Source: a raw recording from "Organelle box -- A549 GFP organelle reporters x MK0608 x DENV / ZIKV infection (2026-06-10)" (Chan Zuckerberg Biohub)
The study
Live A549 human lung adenocarcinoma cells carrying a GFP organelle marker and an mCherry virus reporter are imaged every 6 h, with or without virus, in the antiviral MK-0608 or its solvent DMSO.

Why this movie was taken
It is one field of the uninfected, DMSO (vehicle) control, well 012. The collection compares organelles and reporter across infection and drug; companion movies show Zika-infected and MK-0608-treated wells. Top left: GFP-SEC61B (endoplasmic reticulum), maximum projection that may not span the cells' full depth. Top right: label-free phase, one plane. Bottom left: mCherry pAL17, a ZIKV translocation sensor; from general knowledge, not the record, such sensors are ER-anchored and enter the nucleus when cut by viral protease. Bottom right: merge, GFP green, mCherry magenta. Spinning-disk confocal, 0.352 µm per pixel. Only 4 frames, at 0, 6, 12 and 18 h after the first, so cells can move, divide or detach unseen between them. Contrast is fixed, gamma 0.7; bright parts can saturate. Bleaching, drift and focus are uncorrected. The field was not chosen for what it shows, and fields of one well may overlap.

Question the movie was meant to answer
Without virus or drug, how do the ER marker, the sensor's distribution and the cells look over 18 h, and does anything change?

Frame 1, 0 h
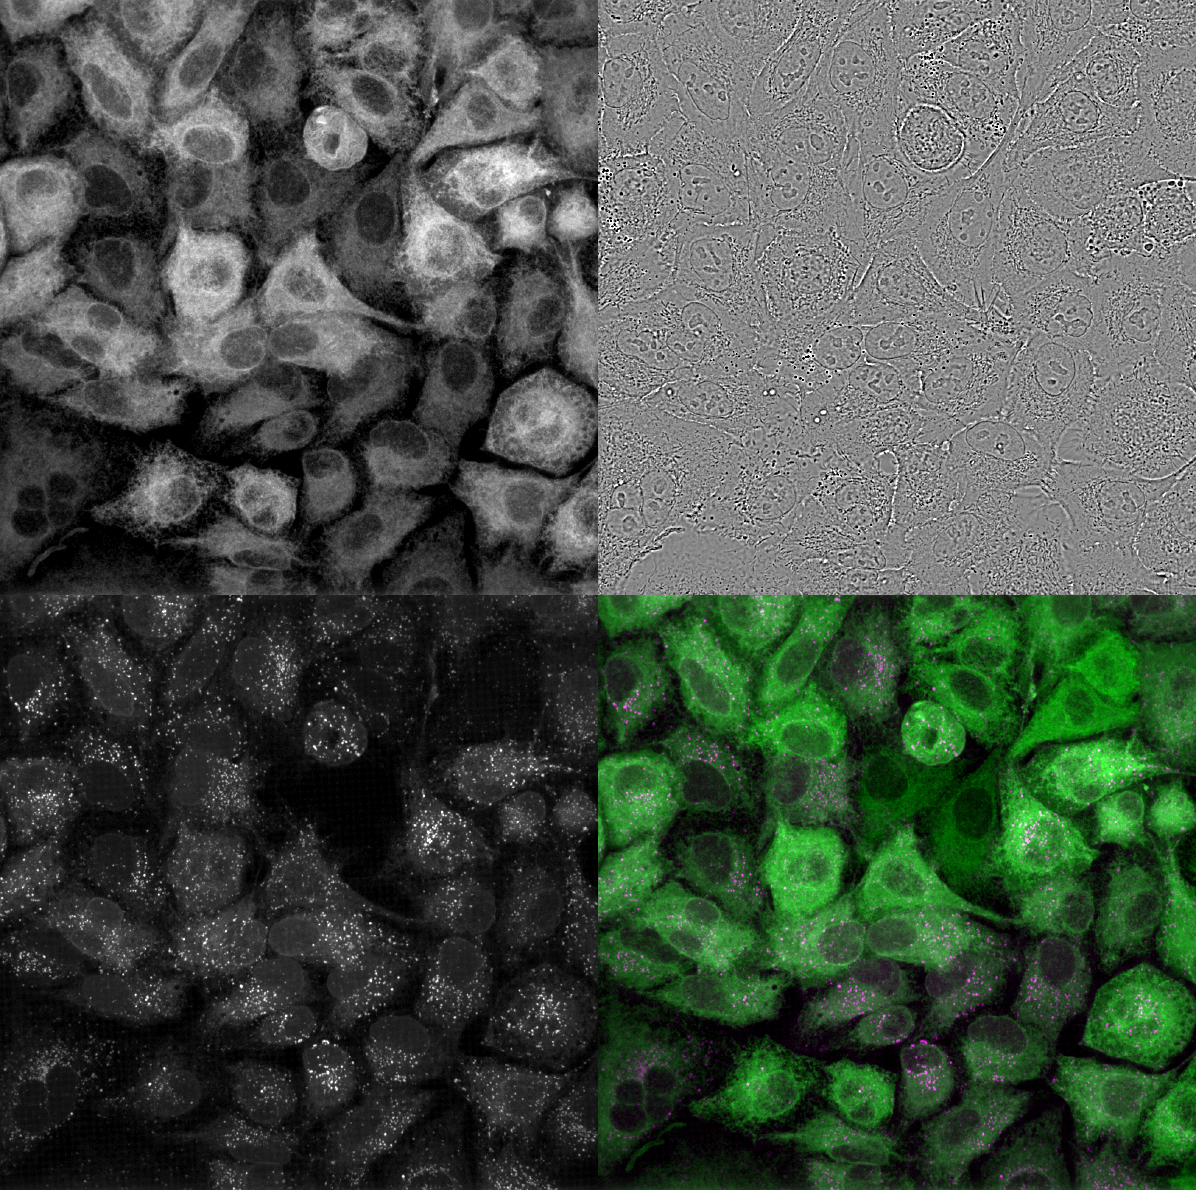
These A549 cells form a nearly confluent epithelial-like sheet, and most carry two reporters. GFP-SEC61B, a subunit of the ER translocon, marks the membrane network where secretory and membrane proteins are made. It outlines nuclear envelopes, is dense around nuclei and thins into a lacy periphery. Flaviviruses such as Zika are known to gather this membrane into dense perinuclear replication compartments [PMC10754076], and their protease, acting at the ER, should cut the pAL17 sensor and release mCherry into the nucleus. With no virus or drug here, the movie probes the baseline: how much ER form, sensor position and cell number vary on their own.

The cells now look healthy and spread, with distinct nuclei and nucleoli in phase. SEC61B level differs about fivefold between dim and bright regions, probably reflecting uneven reporter expression and cell thickness. The sensor shows a faint diffuse pool and many bright cytoplasmic puncta, often beside the nucleus; these may be lysosomes, where mCherry stays fluorescent [PMC3931630], though no marker tests this. Without virus, most sensor-positive nuclei already carry weak mCherry, about as much as the cytoplasm around them, so faint nuclear signal alone cannot mean infection. A few SEC61B-positive cells show almost no sensor, including two neighbouring pairs. One rounded cell, its ER surrounding a small dark centre, is probably in mitosis. A large cell near the lower edge contains several nuclei or nuclear lobes.

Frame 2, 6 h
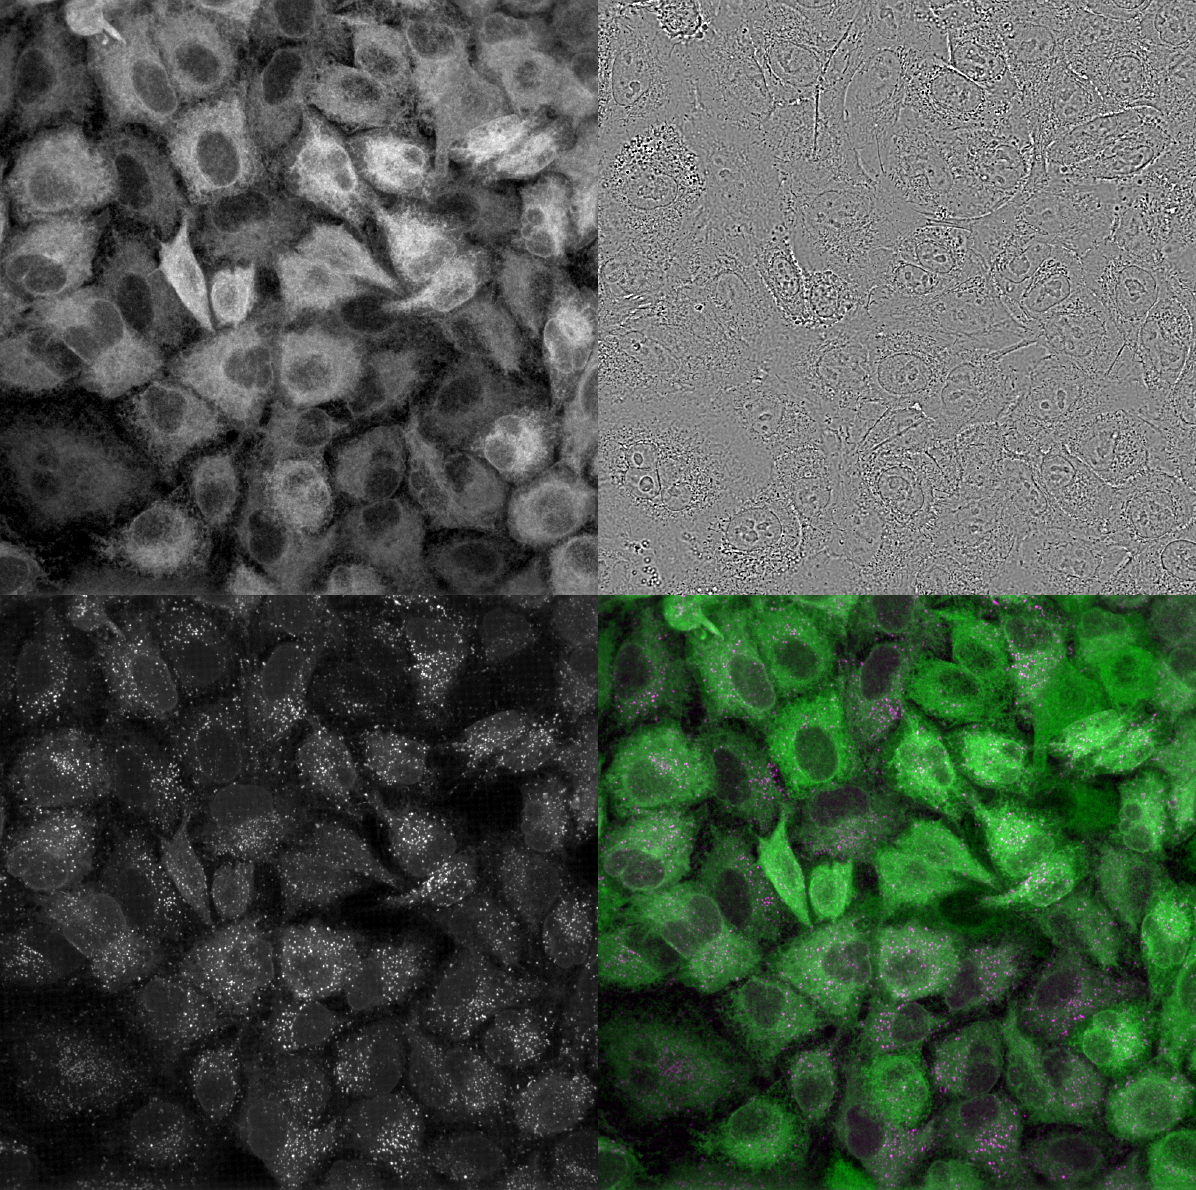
The sheet keeps dividing and filling its spaces while both reporters hold their baseline pattern. ER-bearing cells now cover about 93% of the field, up from 85%, and a hand count of cells or nuclei rises from about 55 to 64. The rounded cell is gone from its place, and two SEC61B-bright, puncta-bearing cells now lie close by; they are probably its daughters, which would fit mitosis, though division itself fell between frames. Lower down, two small, compact neighbours with matching SEC61B and mostly diffuse sensor may be another recently divided pair, perhaps from the bright cell that stood there. Beside them, the triangular, sensor-diffuse cell that had one nucleus now shows two smaller ones in phase, so it too has probably been through mitosis.

The ER still forms dense perinuclear membrane and a lacy edge, with no general collapse or clumping. Bright sensor puncta remain cytoplasmic, nuclear mCherry stays close to the cytoplasmic level, and sensor-poor cells persist, so six hours of uninfected growth produce no clear nuclear shift. The large multinucleate cell is still spread thinly at the lower edge, with at least three nuclei in phase. At the upper edge, a small, rounded, SEC61B-bright cell with a thin tail could be detaching, dying or simply retracting.

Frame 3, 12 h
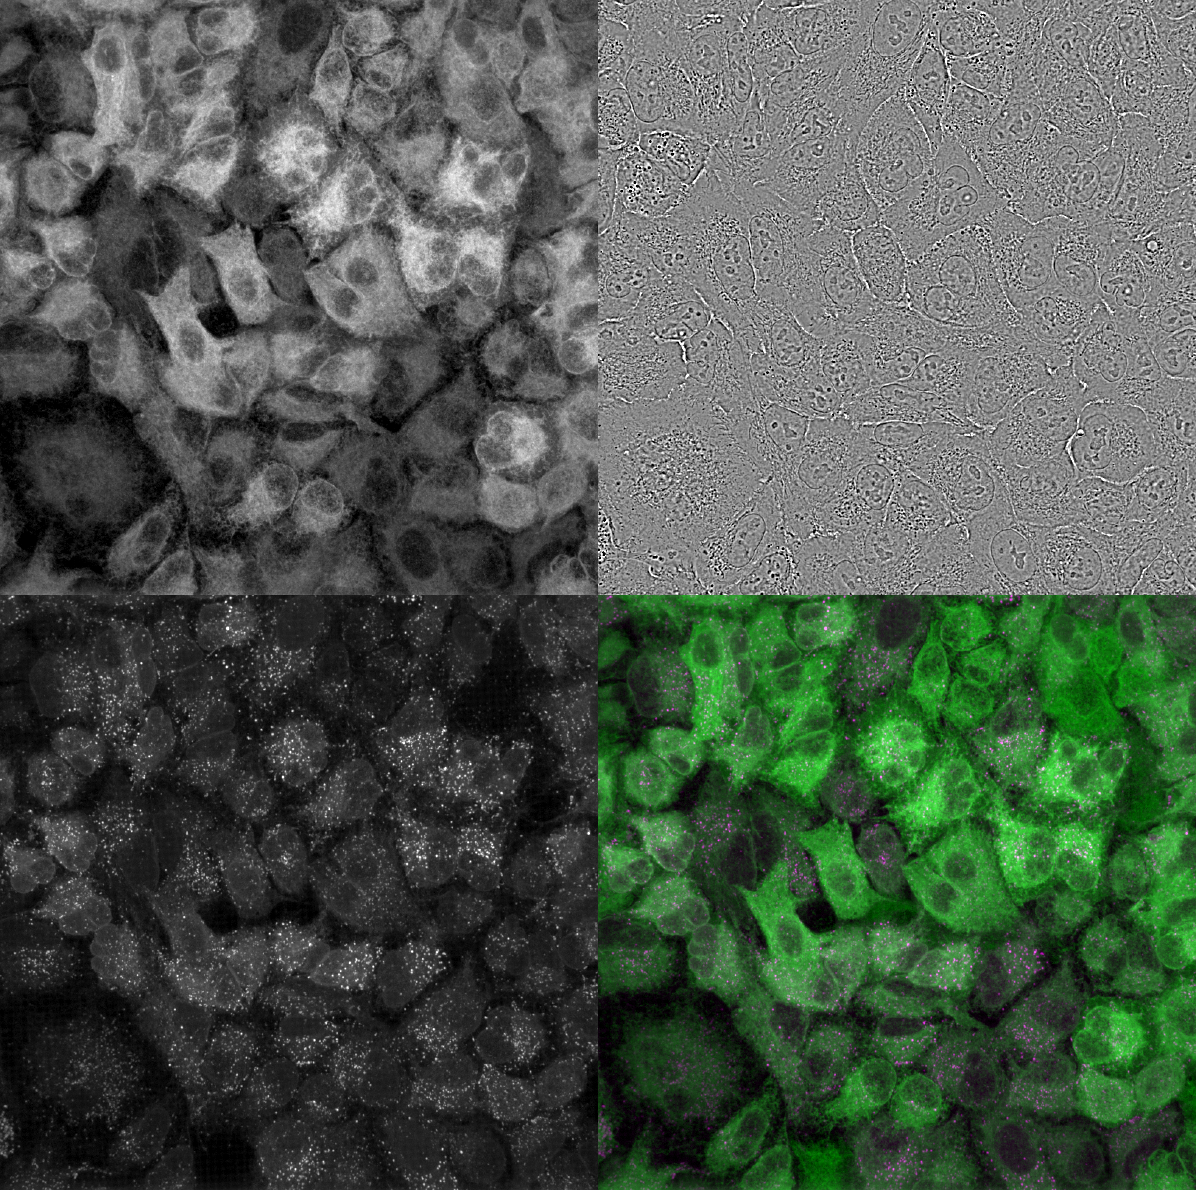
The sheet is packing more tightly as the cells keep dividing and rearranging: the hand count climbs from about 64 to 86 in nearly the same covered area, cells are smaller, and phase shows more sharply ridged borders. Division is the likely main cause, though migration into the field could add cells and no mitosis is caught here. The two compact SEC61B-bright cells have probably become the two polygonal cells flanking a small dark gap, still with mostly diffuse sensor. Spreading like this would fit daughters re-attaching after mitosis. Both reporters are near zero in the gap and phase shows no nucleus there, so it is probably bare substrate or a very thin cell edge. A SEC61B-positive, sensor-negative cell lies just across one of the polygonal cells from it. The bright, puncta-poor cell nearby still holds two nuclei, now with a membrane line running part-way between them, as expected if they belong to two apposed daughters.

Several SEC61B-bright cells now show nuclei split into membrane-ringed lobes, which were rare at 0 h; uneven mitoses could produce them, but no DNA stain tests this. The ER otherwise remains perinuclear and lacy, brighter where cells are compact and probably thicker. Sensor puncta stay cytoplasmic, nuclear mCherry is still weak, and sensor-poor cells persist, so crowding has not produced an infection-like nuclear shift. The large multinucleate cell remains spread, but its nuclei are no longer clear. The tailed cell is no longer recognisable, so its fate is unresolved.

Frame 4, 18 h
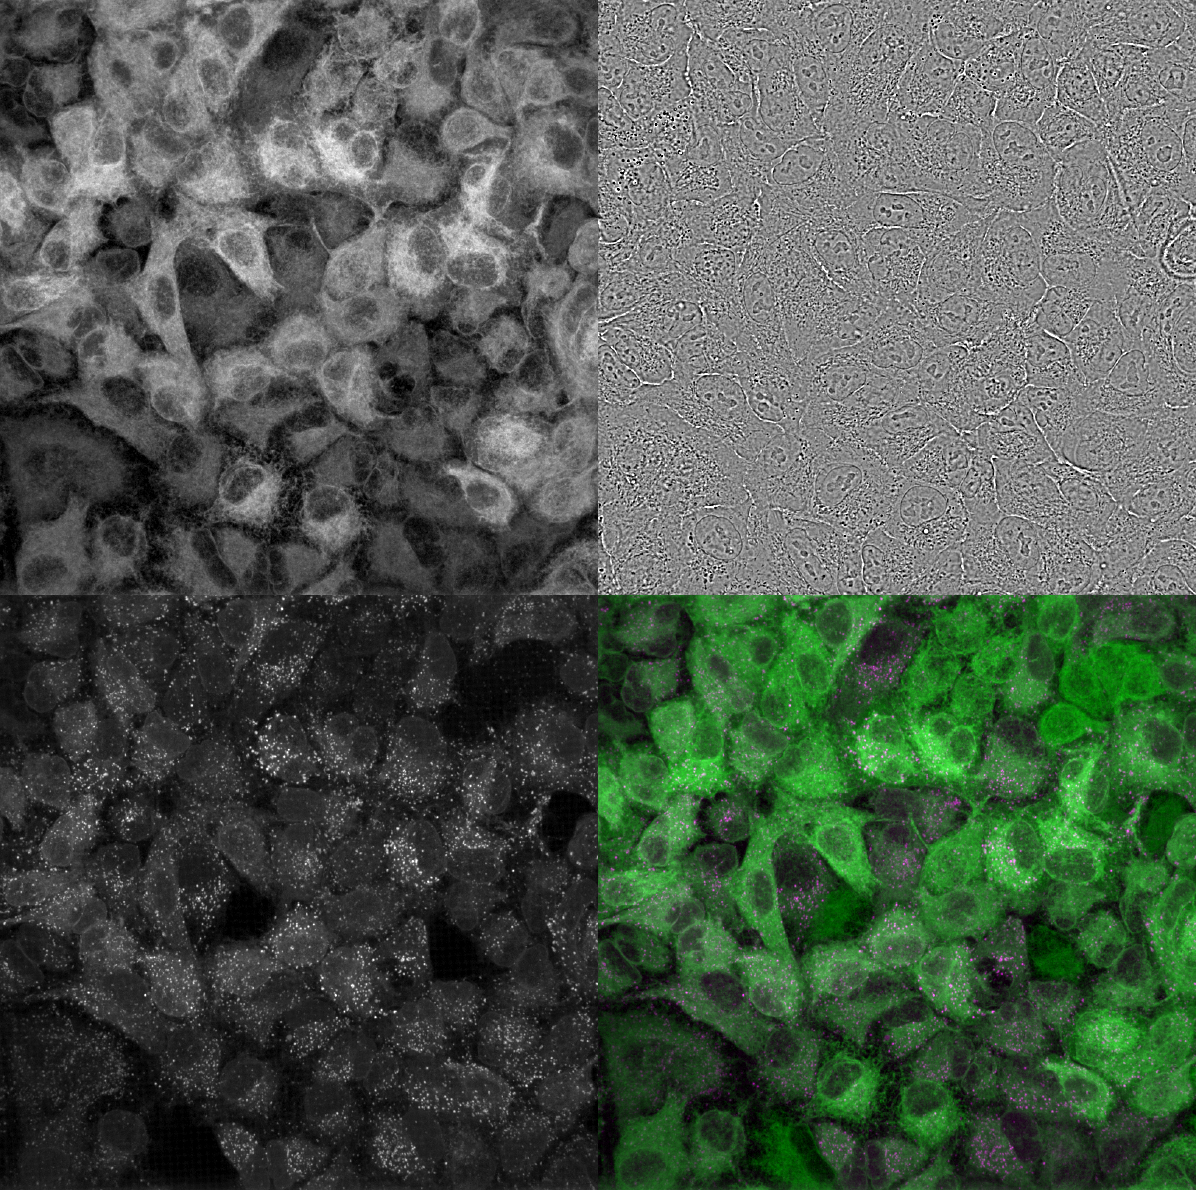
The uninfected sheet keeps rearranging without any infection-like change, and crowding slows: the hand count rises only from about 86 to 95. The dark gap between the two polygonal cells has closed: its likely neighbours now arch around a SEC61B-dim, puncta-bearing cell, beside a SEC61B-positive cell with almost no sensor. That cell is probably the sensor-negative neighbour of 12 h, moved into the space, so bare substrate covered by spreading cells is the simplest reading, though the moves fell between frames. The two-nucleus cell is probably now two adjacent cells with a border between them, which favours apposed daughters. A phase-bright, rounded cell at the field's edge may be entering mitosis or loosening.

Sensor-negative cells persist. The group near the upper edge, two cells at 0 h, now has about four, as a dividing clone that lost or silenced the sensor would, since they keep SEC61B; the lineage was not followed. One SEC61B-dim cell now contains rounded voids excluding both reporters, perhaps vacuoles or engulfed material.

The ER remains perinuclear and lacy, sensor puncta cytoplasmic and nuclear mCherry weak, at about the cytoplasmic level, while a large SEC61B-dim cell, probably the multinucleate one, persists at the lower edge. Over 18 h mean SEC61B in covered areas changes by only about 4%, while the faint diffuse sensor rises by roughly a quarter, perhaps because crowded cells are thicker. Both changes are small beside the differences between cells, so infection must be judged against that heterogeneity.

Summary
A549 cells keep growing as an epithelial-like sheet while GFP-SEC61B marks their ER and pAL17 waits for a viral protease that is absent here. At 0 h the ER is dense around nuclei and lacy at the periphery. The sensor is faint and diffuse with bright cytoplasmic puncta, and most sensor-positive nuclei hold weak mCherry at about the cytoplasmic level. A rounded, probably mitotic cell has gone by 6 h, when two bright cells nearby may be its daughters, and a triangular cell has gained a second nucleus. Two compact cells at 6 h have probably spread into the polygonal pair flanking a gap at 12 h. By hand count the field goes from about 55 cells to 64, 86 and 95, probably mainly through division, though immigration could contribute. By 18 h the gap has closed, probably as neighbours moved into it, including a sensor-negative cell. A large cell, multinucleate at 0 and 6 h, probably persists throughout. Neither ER nor sensor visibly shifts toward an infection-like state, whereas cell number, shape, position and neighbours change greatly.

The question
The movie answers partly. All four frames show the same ER pattern, cytoplasmic sensor puncta and weak nuclear mCherry. In a Zika-infected, DMSO companion field many nuclei fill with mCherry by 12 to 18 h, to roughly two or more times the brightest nuclei sampled here, and SEC61B gathers into bright juxtanuclear masses; neither happens here. In a related DENV sensor, uninfected cells likewise showed no nuclear increase [PMC9640912]. What changes is the sheet: ER-bearing cells go from about 85% to 96% of the field, and cell number rises about 1.7-fold, most from 6 to 12 h. Mean SEC61B in covered areas stays within about 6% of its starting level, while the faint diffuse sensor rises by about a quarter, as it does by roughly 15 to 30% in two other fields of this well. Thicker, crowded cells, more sensor per cell or rising background could each cause that. The frames cannot give division or death rates or exclude brief changes between 6 h samples; bleaching and focus are uncorrected, and one well is not replicated.

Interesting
1. SEC61B-positive cells lack the sensor in all frames, already as two neighbouring pairs at 0 h; the group near the upper edge goes from two cells to about four. They could be a clone that silenced or lost the sensor, which would read as falsely uninfected. Their presence is clear; clonality is a guess, and their total area does not grow steadily. Lineage tracking at short intervals, sorting and regrowth, and PCR for the sensor would test this.

2. Sensor puncta persist in most cells without virus. They may be lysosomes holding mCherry that stays fluorescent there, or sensor aggregates. Their persistence is clear, their identity unknown. LysoTracker or LAMP1 co-imaging, and lysosomal inhibition, would separate these.

3. A large SEC61B-dim cell stays spread for 18 h without visibly dividing; several nuclei are clear at 0 and 6 h but not later. It may be polyploid after failed cytokinesis, or a product of fusion; its dim ER could reflect thinness or dilution. Persistence is probable, origin unknown. DNA staining, z-stacks and mixed-colour co-culture to detect fusion would help, and would also show whether the lobed nuclei seen in other cells at 12 h come from uneven mitoses.

